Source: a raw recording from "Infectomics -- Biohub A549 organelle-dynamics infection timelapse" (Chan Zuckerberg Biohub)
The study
Live A549 human lung adenocarcinoma cells carrying fluorescent reporters are imaged in 3D over time on Mantis, a correlative label-free and light-sheet microscope. Three conditions were filmed with these markers, 81 fields each: uninfected control (well B2), dengue virus at MOI 5 (B3) and Zika virus at MOI 5 (B4).

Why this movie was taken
It is one of the dengue fields in B3, part of a systematic collection and not chosen for what it shows, so it may be uneventful. Left panel: fluorescence, green = CAAX-mScarlet (plasma membrane), magenta = H2B-IFP (nucleus). Right panel: label-free phase of the same field, one plane. No channel reports which cells are infected. 11 frames, 120 min apart, from 5 h to 25 h after infection (taking the archive's 'hours post perturbation' as the first frame); 0.260 µm per pixel. Fluorescence is a projection that may not span the cells' whole depth, reduced in size, shown at gamma 0.7 with fixed contrast; the brightest parts can saturate. Bleaching, drift and focus are not corrected. Fields of one well can overlap and are not independent replicates.

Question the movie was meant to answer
What, if anything, changes in the cells' membranes, nuclei, shape and number during this period after dengue virus is added, and does it differ from uninfected or Zika-infected wells?

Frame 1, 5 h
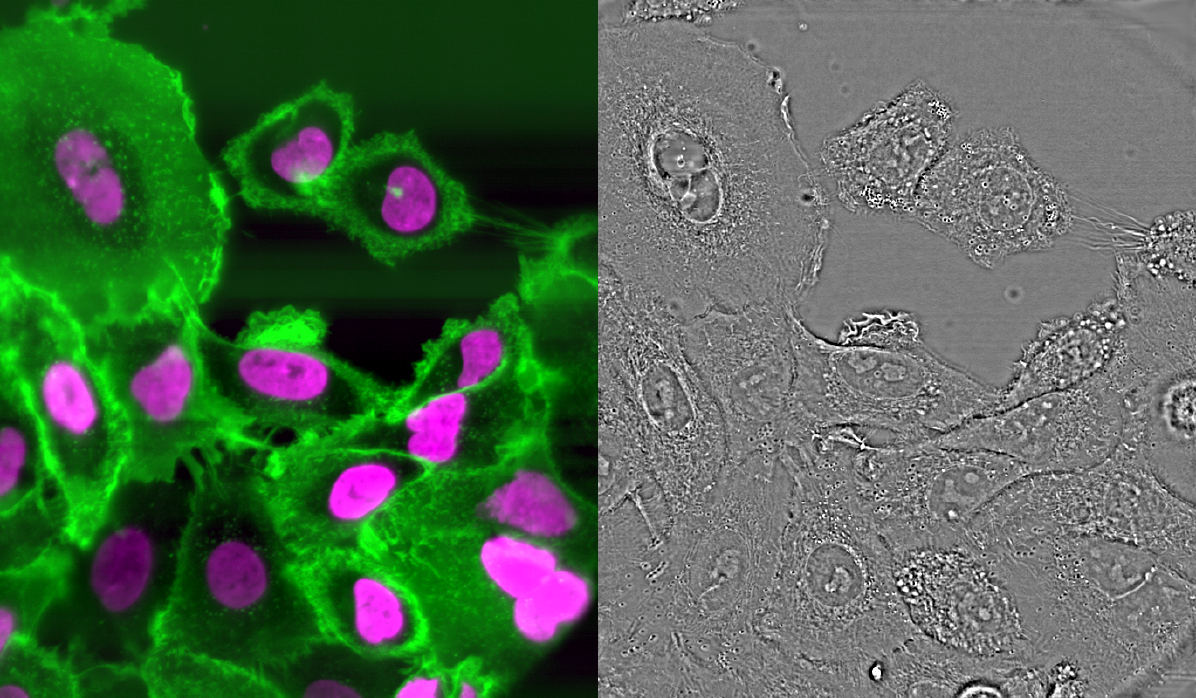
These A549 cells are a lung epithelial line growing as an incomplete sheet around a cell-free gap. CAAX-mScarlet is anchored by its lipid tail to the inner face of the plasma membrane and some internal vesicles, so it reports cell edges and membrane folds. H2B-IFP sits in nucleosomes and reports chromatin. Dengue is known to enter by endocytosis, release its RNA from endosomes and replicate on remodelled ER in the cytoplasm. Neither marker labels virus, so infection can only be inferred from later changes in shape, chromatin or survival.

At 5 h the cells look attached and active. One cell bordering the gap raises a folded membrane ruffle into the free space, evidence of actin-driven protrusion, while a pair in the gap stays tethered to a neighbour by thin fibres, probably left by retraction. The pair's bright CAAX spots beside or over the nucleus are probably Golgi or recycling endosomes. Nuclei are in interphase, with dark nucleolar areas and no condensed mitotic chromosomes. H2B brightness varies, probably through uneven reporter expression. One hugely spread cell has a cleft or paired nucleus, and several cells are packed with granules in phase. Such variety is common in A549 cultures, so none of it can yet be assigned to dengue.

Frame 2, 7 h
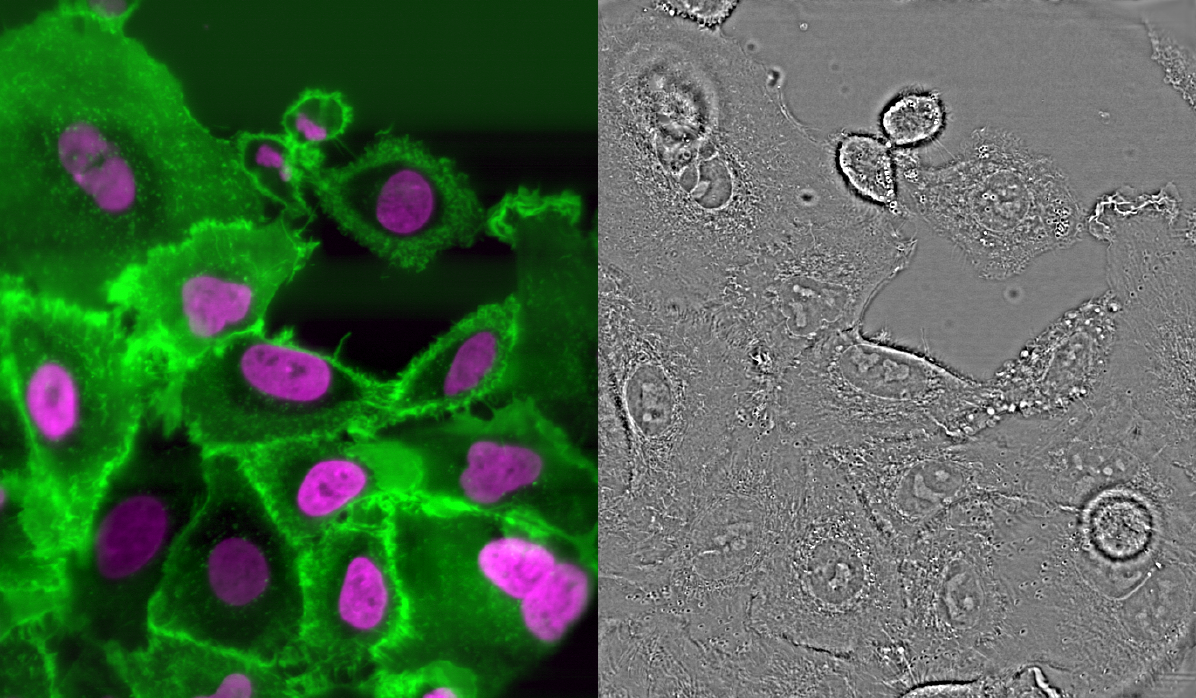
The left cell of the pair in the gap has very probably divided. Two small, rounded cells now sit in its place, each with its own compact H2B-positive nucleus and joined at a narrow neck, as expected for daughters late in cytokinesis. Metaphase and anaphase fell between frames. Two similar, intact bodies fit division better than apoptotic fragmentation, so at least this cell could still cycle after virus was added, whether or not it was infected.

Deeper in the sheet, a smooth sphere about 20 µm across now stands where a flat cell with a dim, ragged nucleus lay at 5 h. It shows no H2B, probably because its chromatin lies outside the projected depth. Mitotic rounding is likely, but a detaching or drifting cell is not excluded.

The sheet is also closing on the gap. A cell behind the edge has moved forward with its nucleus and spread a broad lamella between the giant cell and the formerly ruffling one. That cell's ruffle has collapsed to a taut border, while the neighbour across the gap has lost its tether fibres and now ruffles instead, so protrusion is transient.

One granule-packed cell looks flatter and less granular, so granularity is a poor sign of infection. Nothing here points specifically to dengue.

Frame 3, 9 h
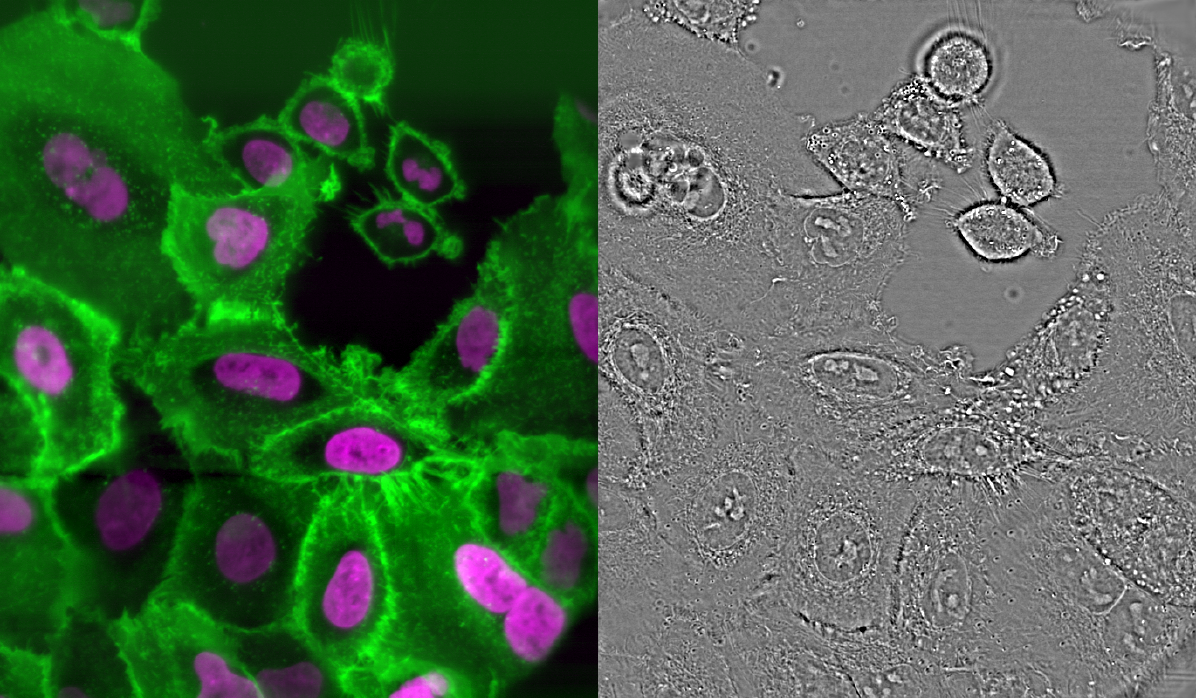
The cells keep cycling, at the gap and in the sheet. The two daughters inferred at 7 h have flattened, with enlarged interphase nuclei, which supports that division. The spread neighbour beside them has very probably divided too. In its place sit two compact cells, touching at one point, with small, lobed H2B nuclei typical of chromatin just out of telophase and with fine retraction fibres. Since it was in interphase at 7 h, rounding and cleavage took under two hours, so mitotic entry was not blocked in this cell, whether or not it was infected.

The sphere seen in the sheet at 7 h is gone. An oval, granular patch there holds two equally dim, notched nuclei, probably the daughters of a further division, though neighbours also moved and the lineage is not certain.

A round cell tethered by long fibres now sits above the first daughters. It shows no clear H2B signal, possibly because its chromatin lies outside the projected depth, so mitosis, detachment and death remain open.

A bright-H2B cell in the sheet has moved toward the gap, elongating and leaving fibres behind it. Round, refractile bodies lie over the giant cell's nucleus; they could be large vacuoles or a rounded cell or debris resting on it, and nothing links them to dengue.

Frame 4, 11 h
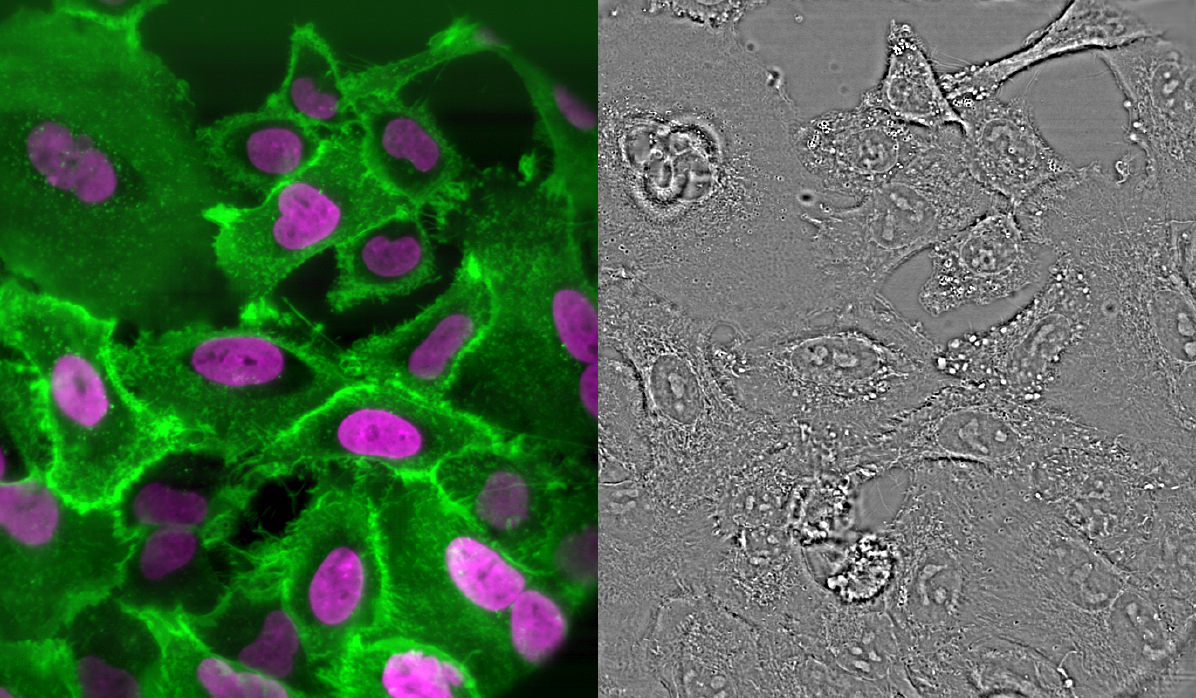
The second pair of daughters has re-entered interphase and is spreading. They have moved apart and flattened, their H2B nuclei have enlarged with only an indentation left from the lobed telophase shape, and nucleoli show in phase, which supports the division inferred at 9 h. With the advancing cell bearing the heart-shaped nucleus, they now break the gap into smaller spaces.

The round tethered cell is gone. A triangular cell and a long, stretched cell occupy that area, so it may have respread, but two-hour sampling cannot prove it.

Two neighbouring flat cells in the sheet below have probably both divided. Where one dim nucleus of about 270 µm² lay at 9 h, two touching interphase nuclei of about 150–175 µm² now lie, each carrying well under the mother's H2B signal, as sisters would. Beside them the other cell's nucleus is missing, and two coarse, refractile bodies sit against a fresh hole crossed by membrane strands. A touching pair fits blebbing daughters late in cytokinesis, with chromatin outside the projected depth; death with retraction remains possible, since the bodies show no clear H2B. Neither event can be assigned to dengue.

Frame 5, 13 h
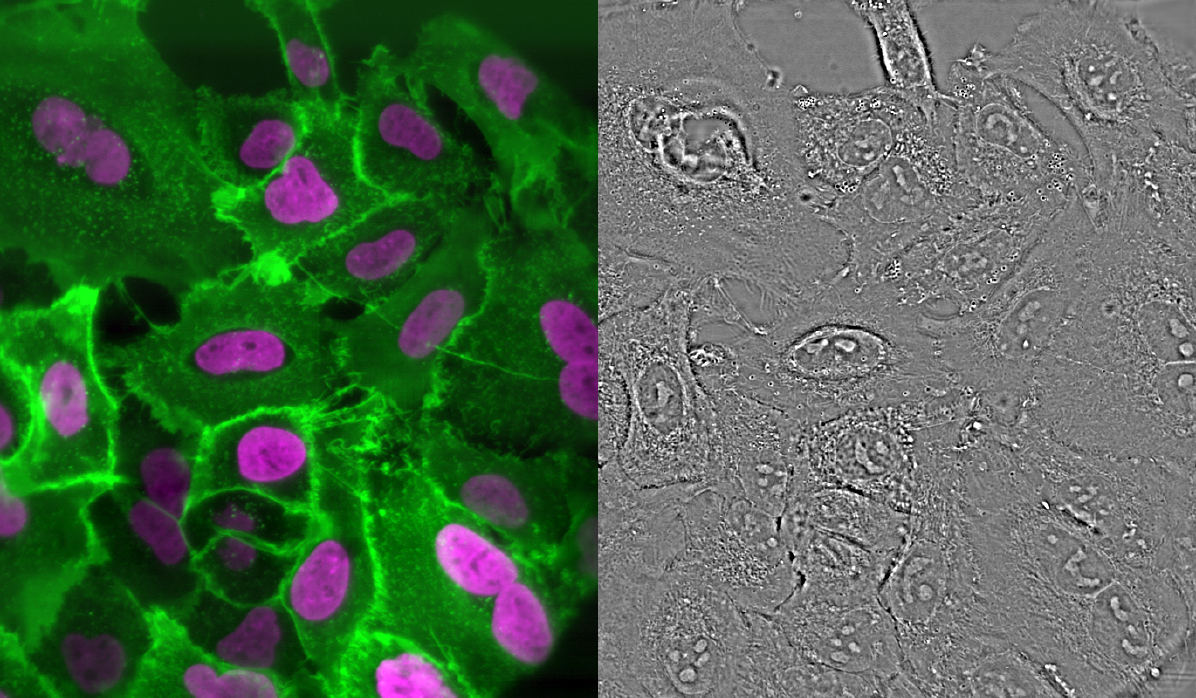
The coarse, refractile bodies of 11 h have become two flat cells sharing a CAAX-rich border, each with a small, faint H2B nucleus, as expected for daughters respreading after cytokinesis. The bodies were therefore probably rounded daughters whose weakly labelled chromatin sat outside the projection. Mitosis itself was missed, so replacement by neighbours remains possible, but intact cells argue against death there. CAAX spots clustered over both nuclei are probably reassembling Golgi or recycling endosomes. The two dim nuclei beside them are still close together, now on either side of a fine CAAX-positive border, which supports their being sisters from a second division at about the same time.

The hole beside them has closed. The bright-H2B cell above has moved in, shortening from a spindle to a compact shape and trailing retraction fibres behind it. Its neighbours have pulled apart on the other side, opening a small new space, so the sheet is rearranging as it fills. Near the upper gap, a daughter from the 9 h division has spread and elongated, closing much of the space.

The refractile bodies over the giant cell's nucleus have merged or shifted. Continued division and migration show no clear dengue-specific damage.

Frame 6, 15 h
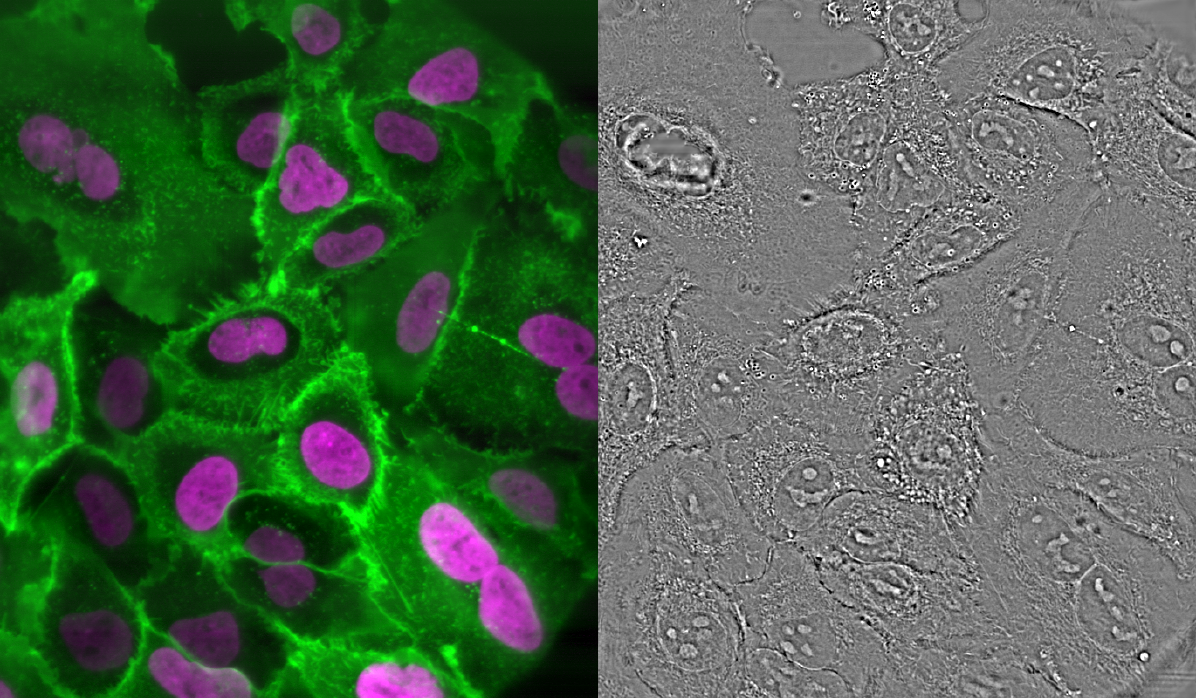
The probable division at 11–13 h now has stronger support. The two small daughters still share a CAAX-rich border, but their nuclei have roughly doubled in projected area, with clearer H2B signal and nucleoli in phase, as expected when chromatin decondenses and cells flatten in early G1. Flattening may also have brought more chromatin into the projection. Each nucleus carries a small pointed beak on the same side, which is unusual for a freshly rounded-up G1 nucleus.

Around them the sheet is rearranging quickly. The other two dim-H2B cells, probably sisters, have separated, the upper one sliding into the former gap beside the bright-edged cell. The two bright-H2B cells have also moved around the daughters. Their paths are ambiguous across two hours, and one now has a granular, ruffled surface.

The broad cell above has pulled in its lamella. Its nucleus is shorter and indented, and fine CAAX-positive projections cover it, probably membrane stored in folds and retraction fibres as it contracts.

The refractile structure over the giant cell's nucleus persists as one large oval. No new mitosis, death or condensed chromatin is evident, so migration and growth continue without damage attributable to dengue.

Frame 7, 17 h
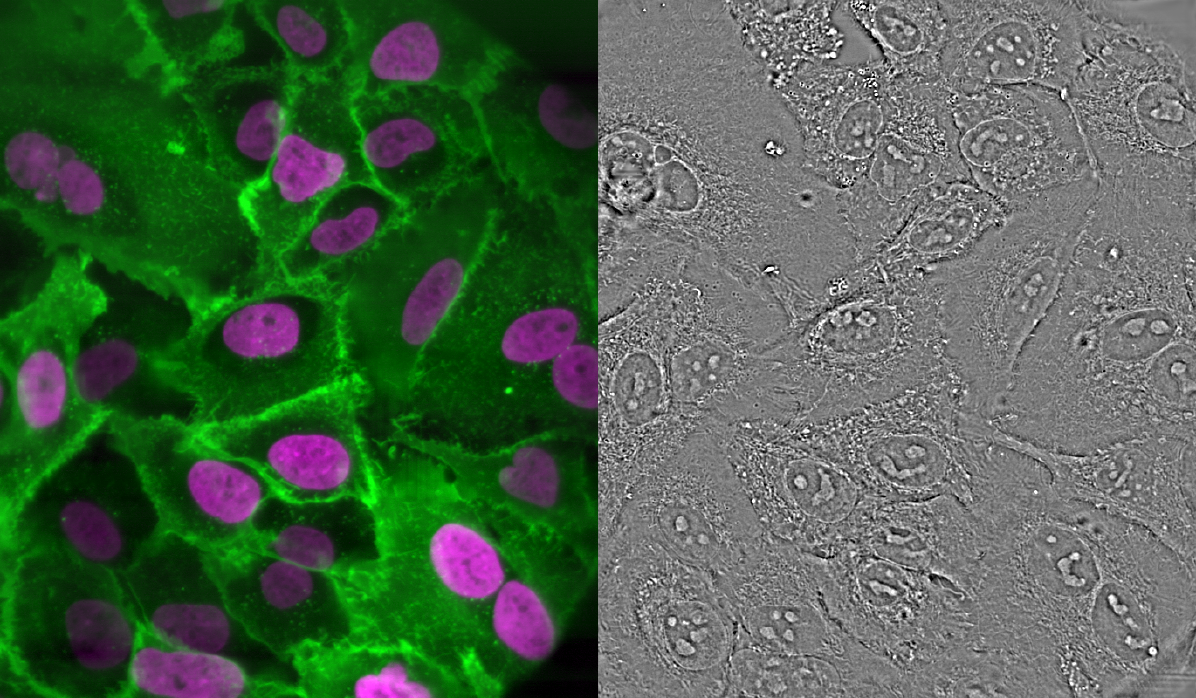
The cell that pulled in its lamella by 15 h has respread, so that contraction was reversible. Its fine CAAX-positive projections are fewer and its nucleus has lost the indentation to become a smooth oval, probably as adhesion and cytoskeletal tension flatten the cell again. The granular, ruffled bright-H2B cell has also smoothed in phase. It now lies against the other bright-H2B cell along a CAAX-rich border, where folded or overlapping membranes probably add signal. Ruffling and granularity thus come and go with movement here and are poor signs of infection.

The two daughters still share a border, but their nuclei have slid sideways relative to each other, so the cells are rearranging without parting. Neighbours have filled most of the upper gap. Over the giant cell, the refractile bodies now cover only one nuclear lobe and expose the other, either because vacuoles have moved or because something resting on the cell is sliding off.

No mitosis, condensed chromatin or clear death is visible. At 17 h these markers show no damage attributable to dengue, though early infection could be invisible to them.

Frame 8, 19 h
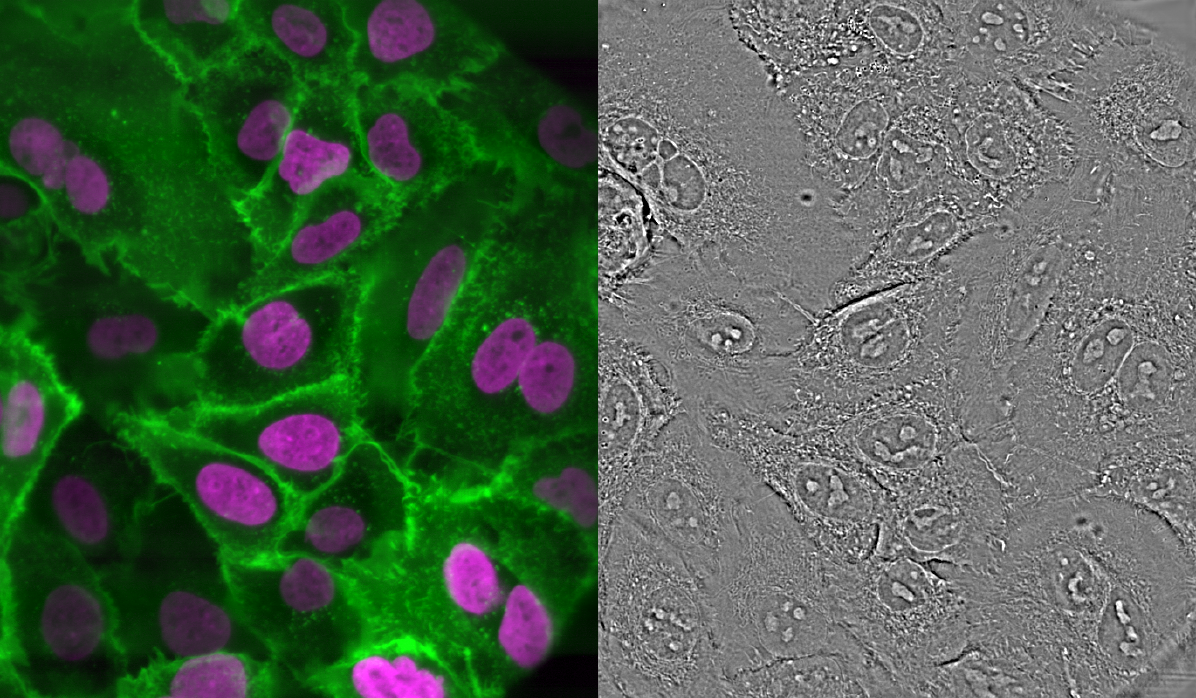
The sheet is still remodelling by migration, with one neighbour giving way as another spreads. The bright-edged cell at the left border of the field has pulled back, and the dim-H2B cell beside it now extends into the ground beneath the giant cell. Its nucleus has stretched and gained a waist, but nucleoli persist in phase, so cytoskeletal squeezing is likelier than division. The paired bright-H2B cells have narrowed to a shared spearhead, with a fine CAAX-positive fibre left beside them, consistent with lamellar retraction.

The two daughters' nuclei have moved apart, although the cells still appear to touch. The giant cell's nuclear region is now clear of refractile bodies. Phase outlines separate two large compartments and smaller ones between them, and all hold H2B, so the cell carries two large nuclei or lobes with small extra ones, probably micronuclei, a state that usually follows faulty division. A rounded, granular body with a dim H2B nucleus now presses in beside them, probably a neighbour entering the field, or the body that had lain on top.

No mitosis or condensed, fragmented chromatin is evident, and nothing points specifically to dengue.

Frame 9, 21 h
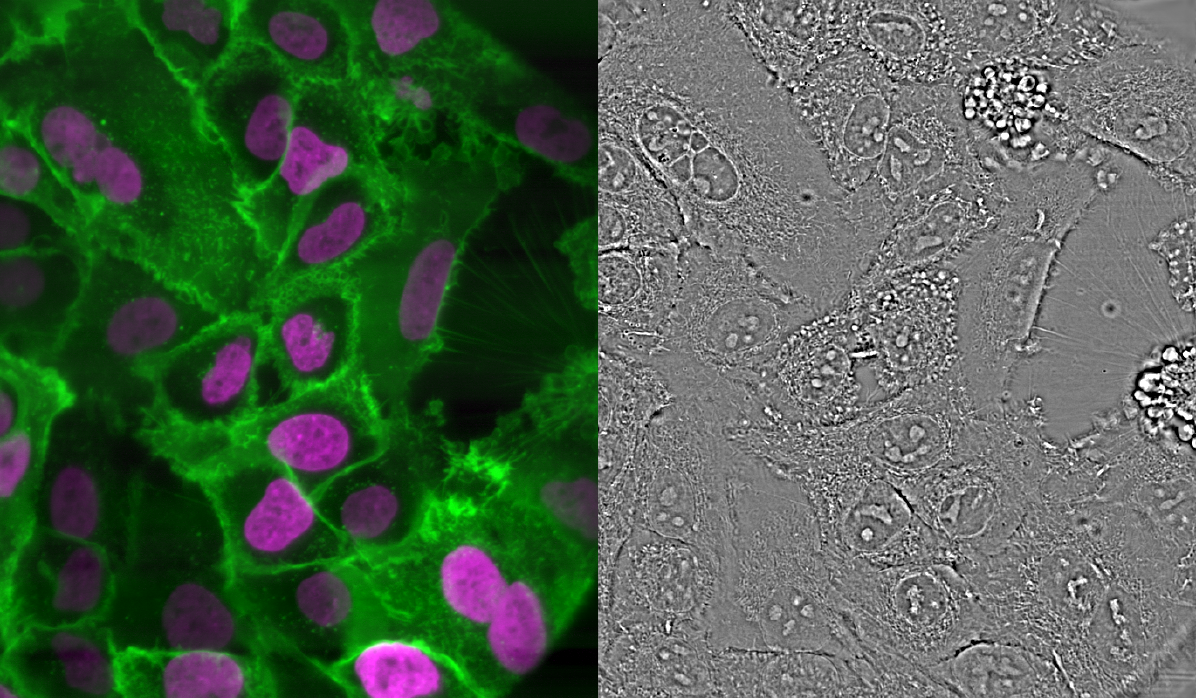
The sheet shows its first convincing damage, beside another division. In the upper sheet, the cell with a kidney-shaped nucleus has probably died by apoptosis: its nucleus is gone, and a cluster of refractile blebs nearby holds small, dim H2B fragments. The broad cell with two touching nuclei at the right has also withdrawn, baring a large space crossed by fine CAAX-positive retraction fibres. A blebbing body at the field edge is probably its remnant, but a cut-off view and no clear H2B leave that unproven.

In the centre, a cell with one large round nucleus has become two granular cells with smaller, notched nuclei, very probably early-G1 daughters. Division thus continues beside death.

The daughters of the 11–13 h division are not fully separated. Their nuclei now lie about 25 µm apart, and a faint H2B-positive thread runs from one toward the other: probably a chromatin bridge, DNA that failed to segregate and is drawn out as the sisters part.

The giant cell keeps the same partitioned nucleus as at 19 h.

Dengue can trigger apoptosis in A549 cells (PMC3817122), but without an infection marker, background death or imaging stress remains possible.

